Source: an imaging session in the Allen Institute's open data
# The inhibitory cells that pictures hold down: an hour in the visual cortex of a running, unrewarded mouse

This mouse was meant to lick for water whenever a picture changed. Not one lick was registered. Instead she ran 1.4 km in an hour while the pictures flashed in front of her, and the session shows what cortical inhibition does when seeing earns nothing.

In the upper layers of her primary visual cortex, 38% of the inhibitory neurons grew active when a picture failed to appear. That looks like surprise. But most of the same cells were already more active on a blank screen before the day's first picture, and they returned to that state when the pictures ended. The stream of images held them down, and a missing image let them begin to recover.

How firmly they were held depended on history. Over the first twenty minutes their small rise ahead of each image grew stronger. And two pictures of the eight, if they kept repeating, let their activity swell over many seconds.

## The circuit and the experiment

Inhibitory neurons control when and where the excitatory cells of cortex can fire. Other work has sorted them into families. Parvalbumin (PV) cells inhibit near the cell body. Somatostatin (SST) cells inhibit dendrites and favour large, strong stimuli. VIP cells mainly inhibit SST cells and are inhibited by them in return. Neurogliaform cells, common in layer 1, spread a slow inhibition around them. In this mouse, a four-month-old female, the calcium indicator jGCaMP8s was targeted to inhibitory neurons of every family. The families were recorded together but cannot be told apart.

The recording covers 586 cell bodies at eight depths from 42 to 312 µm, nominally layers 1 and 2/3, each sampled 9.5 times a second. Signals are changes in fluorescence, in percent of a cell's resting brightness unless stated, and stand in for firing. Surrounding fibres add a glow, which is partly removed unless stated. Uncertainties are standard errors.

A natural picture appeared for 250 ms every 750 ms, with grey between. After ten or more repeats, as a rule, it changed to another of eight pictures. There were 353 changes, and 188 flashes were omitted at random. Five minutes of grey preceded this hour, and five minutes of grey and five of a film followed. The pictures were the protocol's second set, normally introduced after training on a first set and already seen on an earlier day.

The mouse was moving 88% of the time, and her median speed was 43 cm/s. She was given five free drops in the first minute and earned none. Whether she ignored the spout or the lick sensor failed is unknown.

## 1. A missing image divides the inhibitory cells, partly by depth

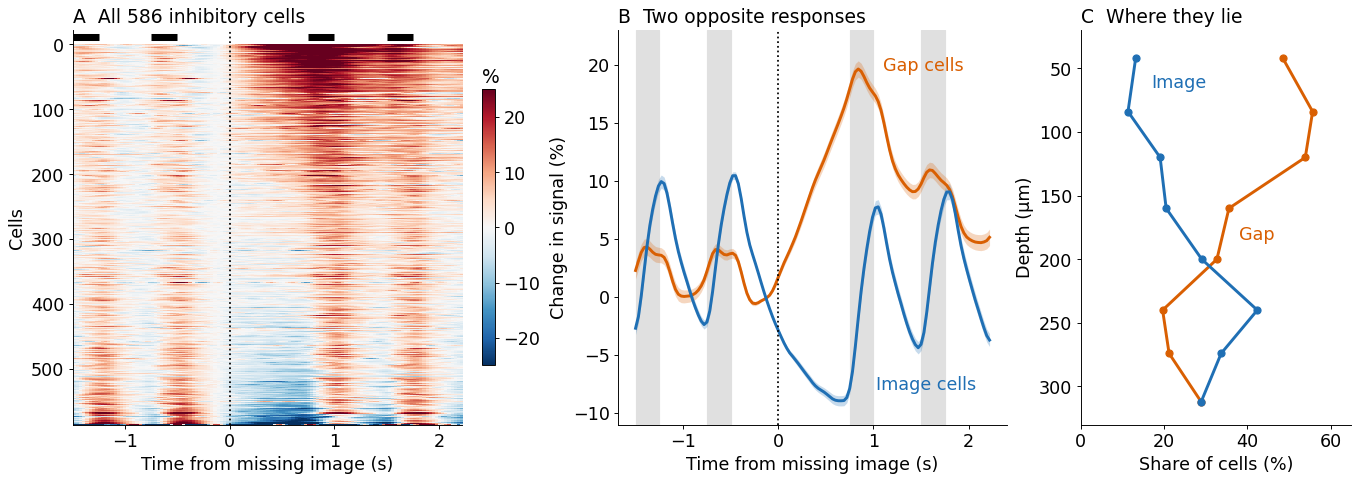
*Responses around an omission. Black bars and grey bands mark images. Cells in A are ordered by one half of the omissions and shown for the other half.*

Most cells, 76%, rose by more than 2% with an ordinary flash, though only 39% did with the glow fully removed. The population began to respond within about 50 ms. Among 349 strongly driven cells, the fastest tenth reached half their peak by about 50 ms and the slowest tenth needed more than 210 ms. Cells kept their place in this order across separate sets of trials (correlation 0.85), but the order had little to do with depth.

Omissions separated the cells more sharply. In 221 cells, called gap cells here, the signal climbed reliably by more than 5% during the missing image and the grey after it. Their average climb was 15%, against a response of under 3% to a real image. As a group they rose on 97% of omissions. Cells picked on half the omissions climbed by 14% on the other half.

Another 143 cells (24%), called image cells, responded to each flash by 7.5% and sank by 9% when it was missing, as calcium from the last flash faded. The remaining cells lay in between, so the two groups are the ends of a continuum.

Gap cells made up 53% of the cells at 42–120 µm and 23% at 240–312 µm. Image cells went the other way, from 15% to 35%. Both kinds occurred in every plane, and depth explained only 11% of the variation in omission responses.

VIP cells are known to ramp up during omissions in this task (Garrett and colleagues, eLife 2020), so many gap cells are probably VIP cells, and many image cells PV or SST cells. But gap cells also made up 49% of the shallowest plane, in layer 1, where VIP cells are normally a minority. Other layer 1 types may well share the behaviour.

## 2. The omission response is mostly a return to the blank-screen state

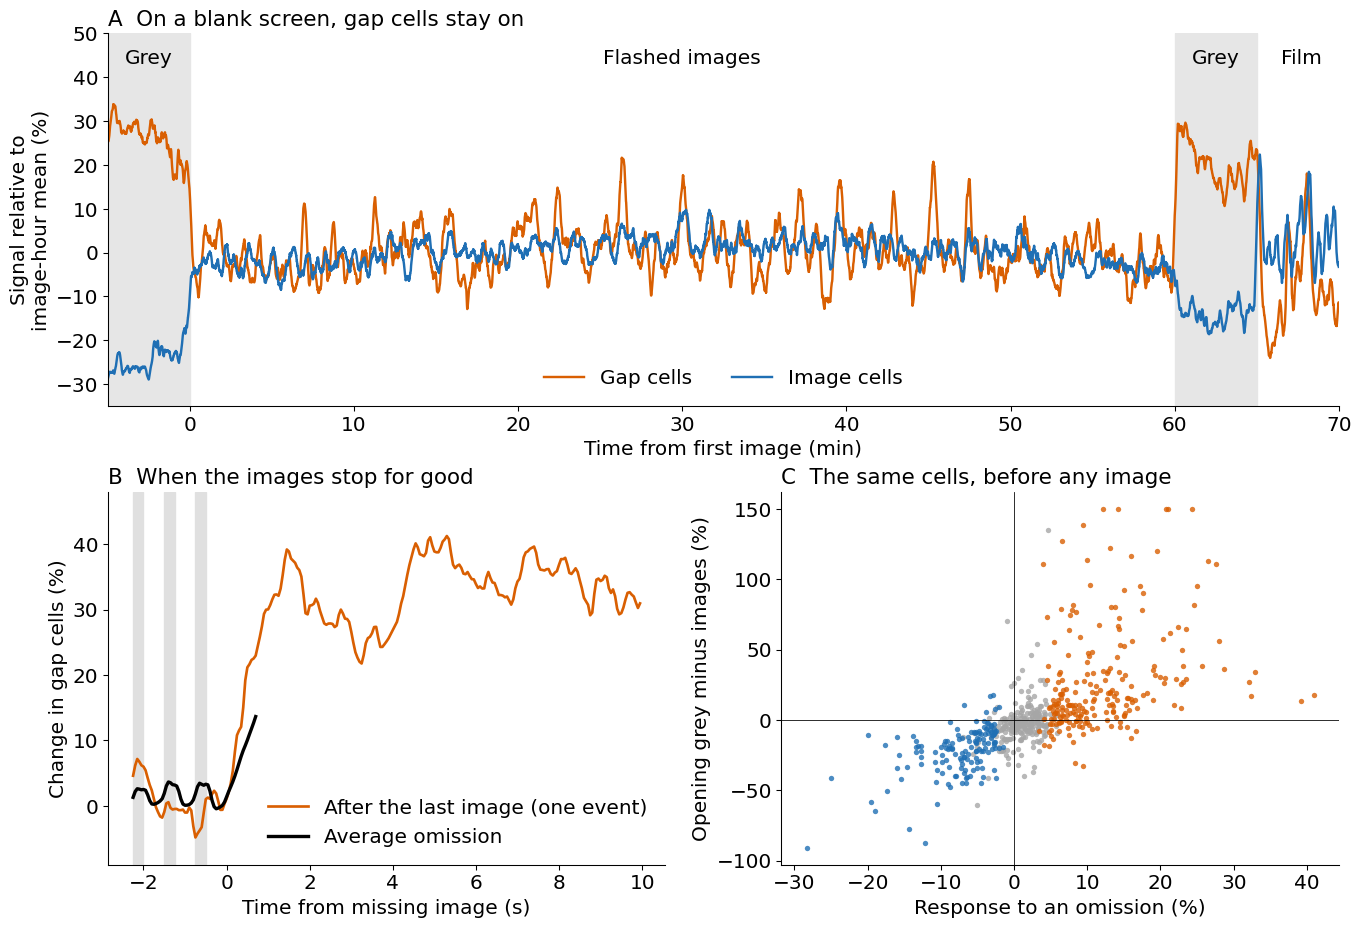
*Both groups across the session (A), gap cells after the final image (B), and each cell's omission response against its preference for the opening grey (C; five cells are capped at 150%). Percentages here refer to each cell's mean brightness during the images.*

A cell that signals a broken expectation should change course when the image is due, and should fall quiet once nothing is expected. Gap cells did neither. Their climb began about 350 ms after the previous image vanished, which is 150 ms before the next was due. It passed through the due time without a jump and continued at about two percentage points every 100 ms until a real image cut it off. The mouse slowed by 6 cm/s on average after an omission, but the climb was the same whether or not she did.

When the images stopped for good, gap cells climbed for about 1.5 seconds and stayed up. In that closing grey period 79% of them were more active than during the preceding images, and 76% still were in its fifth minute.

The opening grey period is the stronger test, because no rhythm had yet been set up that day. There, 82% of gap cells were brighter than during the first five minutes of images, by a median of 15% for the group. Of the image cells, 96% were dimmer. These figures compare only stretches of running, at 46 and 48 cm/s. Across all cells, preference for the opening grey predicted the omission response with a rank correlation of 0.77, and the relation held at every depth. The film, which has no blank gaps, pushed 88% of gap cells down again.

The likely mechanism is steady excitation in a running animal, opposed by inhibition that images recruit. VIP cells are known to be suppressed by high-contrast stimuli that drive SST cells (Millman and colleagues, eLife 2020). Electrical recordings in this task also found that firing in visual cortex ramps straight through an omission (Nitzan and Buzsáki, Science Advances 2025).

The account is not complete. Eighteen percent of gap cells did not prefer the opening grey, and among gap cells alone the correlation was only 0.42. A smaller signal of expectation could be riding on the recovery.

## 3. Within twenty minutes, gap cells rise more strongly ahead of the image

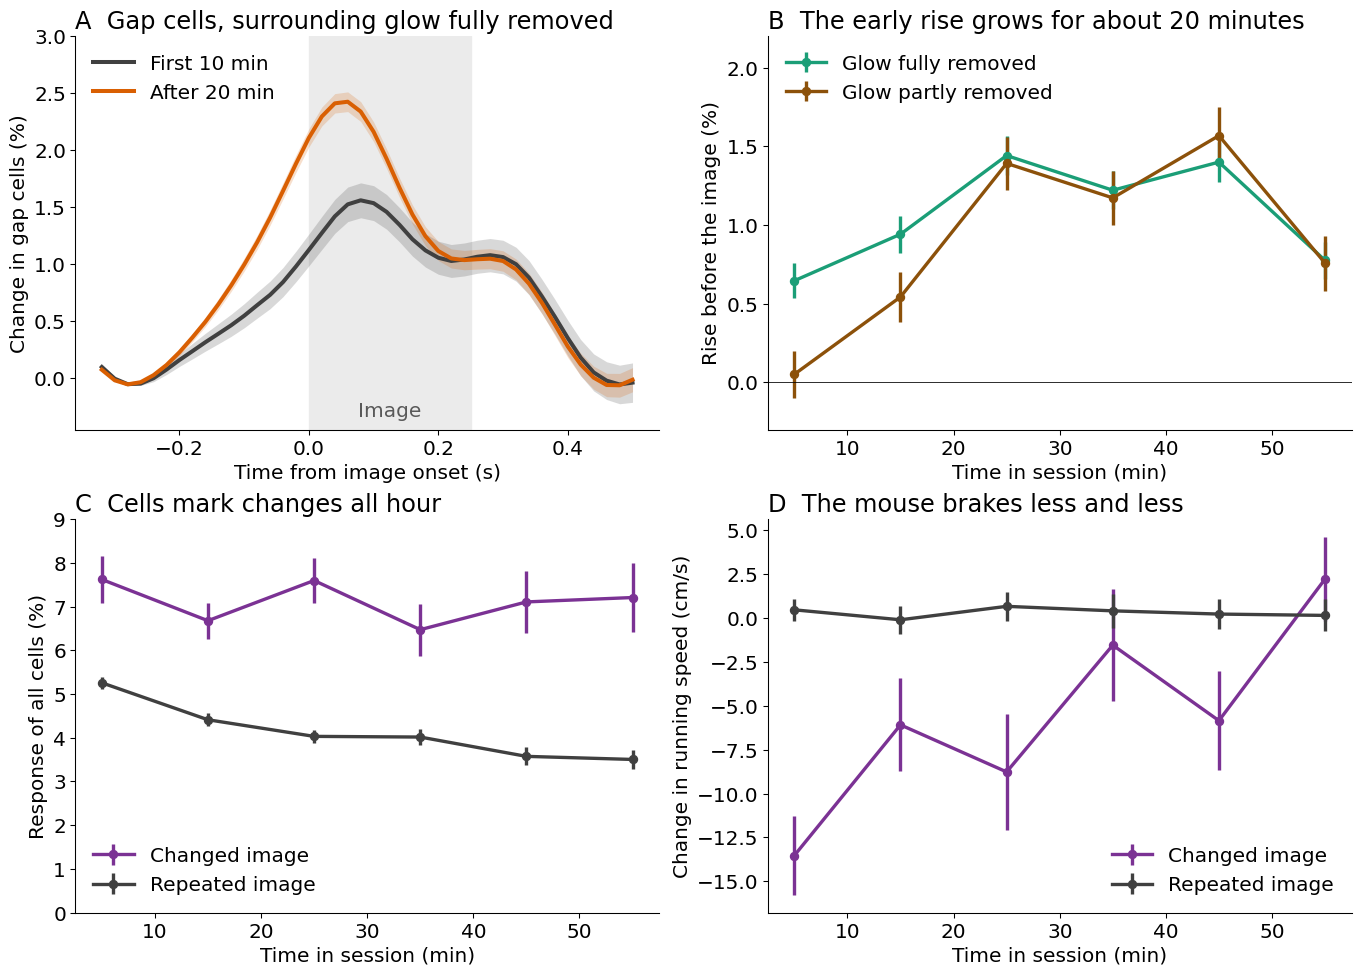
*Gap cells around an ordinary repeated image (A, B), and the responses of all cells and of the mouse to changes (C, D).*

Gap cells began to recover even in the ordinary half second between images, and this early rise grew. With the surrounding glow fully removed, it was 0.6 ± 0.1% over the last 300 ms or so of grey in the first ten minutes, and 1.2 ± 0.1% after twenty minutes. It grew in about 70% of gap cells, at every depth and for all eight pictures. The rise in their estimated spiking also doubled. It remained larger when running speed was matched, and slipped back in the last ten minutes, when the mouse ran less.

With the glow only partly removed, the growth looked twice as large, from 0.0 to 1.2%, and a step during the image shrank from 2.4% to 0.4%. But the glow itself follows each flash, and removing it fully abolished most of that step. Gap cells therefore seem to have strengthened a pattern they had from the start: 49 showed the early rise in the first ten minutes, and 86 in the third ten.

Garrett and colleagues found that VIP cells are driven by novel images but ramp up between familiar ones. They compared separate sessions, and left open whether the switch needs reward. Here the ramp strengthened within one sitting, with no water earned. Since the mouse had probably seen these pictures before, this may be a daily re-familiarisation and not first learning.

The growth need not mean that the cells learned the rhythm. Over the hour the image cells' response to repeats fell from 9.3% to 6.6%, with most of the loss in the first twenty minutes. If each image leaves less inhibition and less leftover calcium behind, the gap cells' recovery will show sooner, and will look like anticipation. Their climb during omissions was also somewhat smaller in the first ten minutes, 12% against 15–16% later.

## 4. The cells keep marking changes as the mouse's reaction fades

A changed picture evoked 7.1% across all cells, against 4.2% for a repeat (3.2% against 1.6% with the glow fully removed). The excess was reliable in 61% of cells, and only 3% showed the reverse. It was spent almost at once: by the third flash the response was down to 4.4%.

The mouse noticed the changes too. In the first twenty minutes she slowed by 9.4 ± 1.7 cm/s after a change. In the last twenty she slowed by 1.9 ± 1.8 cm/s, no more than chance. She was running less by then, but even when she was at speed, her extra braking after a change shrank from about 11 to 4 cm/s.

The inhibitory cells did not follow her. Their change response was 7.2% in the first twenty minutes and 7.1% in the last. It was also 7.1% on the 58 changes through which she ran steadily, so braking did not cause it. Responses to repeats fell by about a third between the first and last ten minutes. That hints that slow habituation spares changes, but change responses were too variable to establish a difference between the two trends.

The simplest mechanism is that a new picture arrives through synapses that the previous one has not tired. Whatever made the mouse brake less, this part of her cortex went on registering the event.

## 5. Two pictures set off a slow swell

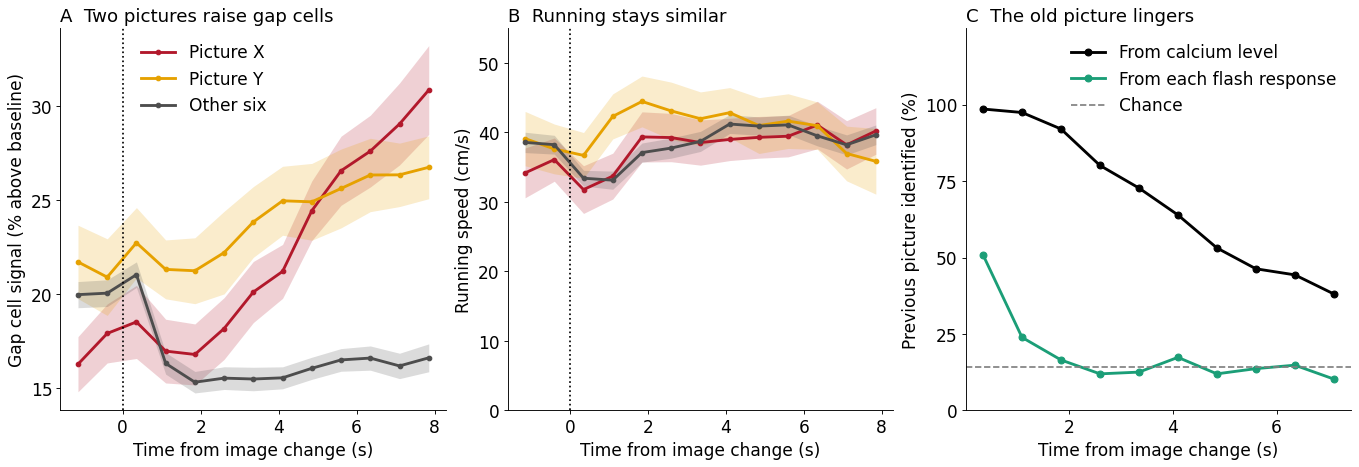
*Gap cell activity (A) and running (B) as a new picture repeats, and how well the population reveals the picture that came before (C).*

The least expected result is that the pictures differed greatly in what they did over seconds. Six of them kept gap cells low, at around 16% above rest, for as long as eight seconds. Two did not, and in runs longer than nine seconds both brought gap cells to about 30%. They are called X and Y here, because the pictures themselves were not available to inspect.

Under Y, gap cells escaped the usual drop after a change and drifted up from 22% to 26%. Y was also the picture whose flashes drove image cells least. The picture that drove image cells most held gap cells lowest, at 13%. Both facts fit inhibition of one group by the other, although another picture left the image cells' sustained level lower than Y did without freeing gap cells.

X does not fit. Gap cells climbed from 18% on the second to fourth flashes to 28% on the eighth to tenth, and they were still rising at eight seconds. The flat start probably hides the usual drop after a change, since X gained on the other six pictures from the outset, by about two points a second. The swell appeared in 27 of 35 runs of this picture and was equally large in both halves of the hour. Shuffled picture labels almost never produced such a swell for any of the eight (p < 0.001). It reached 47% of all cells and 62% of gap cells. It was strongest near the surface, where gap cells gained 17 percentage points at 42 µm, against 5 at 312 µm.

Image cells were strongly active throughout X and even gained two points, so the swell was not a release from them. Running does not explain it either, since the mouse ran at about 40 cm/s under X as under the others. A general brightening of the tissue is unlikely, because gap cells rose more than image cells in the same plane at seven of eight depths. Their estimated spiking rose too, by about 40%, though accumulating calcium may add to the swell.

VIP cells are known to grow more active over seconds of sustained stimulation (Heintz and colleagues, Nature Communications 2022). This session suggests that such growth can depend heavily on what is shown. One guess is that X engages slow feedback or neuromodulatory input, both of which are dense in layer 1. Another is that X arouses the mouse or shifts her gaze without altering her pace. No pupil measurements were available to decide.

## 6. The previous picture lingers in the cells' calcium

Although these cells responded broadly, together they identified the picture on the screen on 99% of held-out flashes. They also retained the one before. Two seconds after a change, the pattern of calcium levels revealed the previous picture on 92% of trials. Seven seconds and ten flashes into the new picture, it still did so on 38%, where chance is 14%. The upcoming picture could not be read in this way, which argues against slow drift or a quirk of the sequence.

Three to six seconds after a change, 109 cells carried a reliable trace, including 37% of the shallowest plane and 16% of the cells below. In 102 of them the trace was a continuation: a cell that had been high for the old picture stayed somewhat high. Fatigue would have given the opposite sign.

This should not yet be called a memory in firing. The quick response to each new flash lost all detectable sign of the old picture by the third flash, and estimated spiking revealed it on only 31% of trials at two seconds. Slow clearance of calcium from cells that have been firing for many seconds probably accounts for much of the trace.

## 7. The two groups oppose each other only with respect to the screen

If gap cells and image cells formed a simple seesaw, one group would fall whenever the other rose. Running instead raised both, gap cells from 11% to 21% above rest and image cells from 8% to 19%. Overall, 63% of cells rose with speed and 12% fell. This agrees with the finding that running boosts VIP, SST and PV cells alike during visual stimulation (Pakan and colleagues, eLife 2016).

Even with picture, time and speed accounted for, the two groups fluctuated together from flash to flash. Their correlation was 0.51, or 0.39 with the surrounding glow fully removed. The size of the image cells' response to one flash also failed to predict the gap cells' climb in the omission that followed (correlation −0.03). This counts against the idea that the image cells, taken as a whole, set the gap cells' level from moment to moment, though shared arousal or brain movement could mask their inhibition.

Running also appeared to fuel the climb. It was 15% on 65 omissions during steady running and 7% on the nine when the mouse stood still.

## What the session suggests

Two influences seem to act on this inhibitory network. One, tied to running and probably to arousal, lifts most cells together. The other, the presence of a picture, moves activity away from a mostly superficial set of cells and towards a mostly deeper set. When the picture goes, activity takes a second or two to move back, and an omission catches the first part of that return.

All of this comes from one patch of cortex in one unusually active mouse, whose imaging planes drifted by 5 to 11 µm during the session. The cell families and the connections between them are inferred from other work, and no excitatory cells were recorded. Whether the gap cells' activity on a blank screen quiets the cortex or, by inhibiting other inhibitory cells, readies it for the next image remains open.

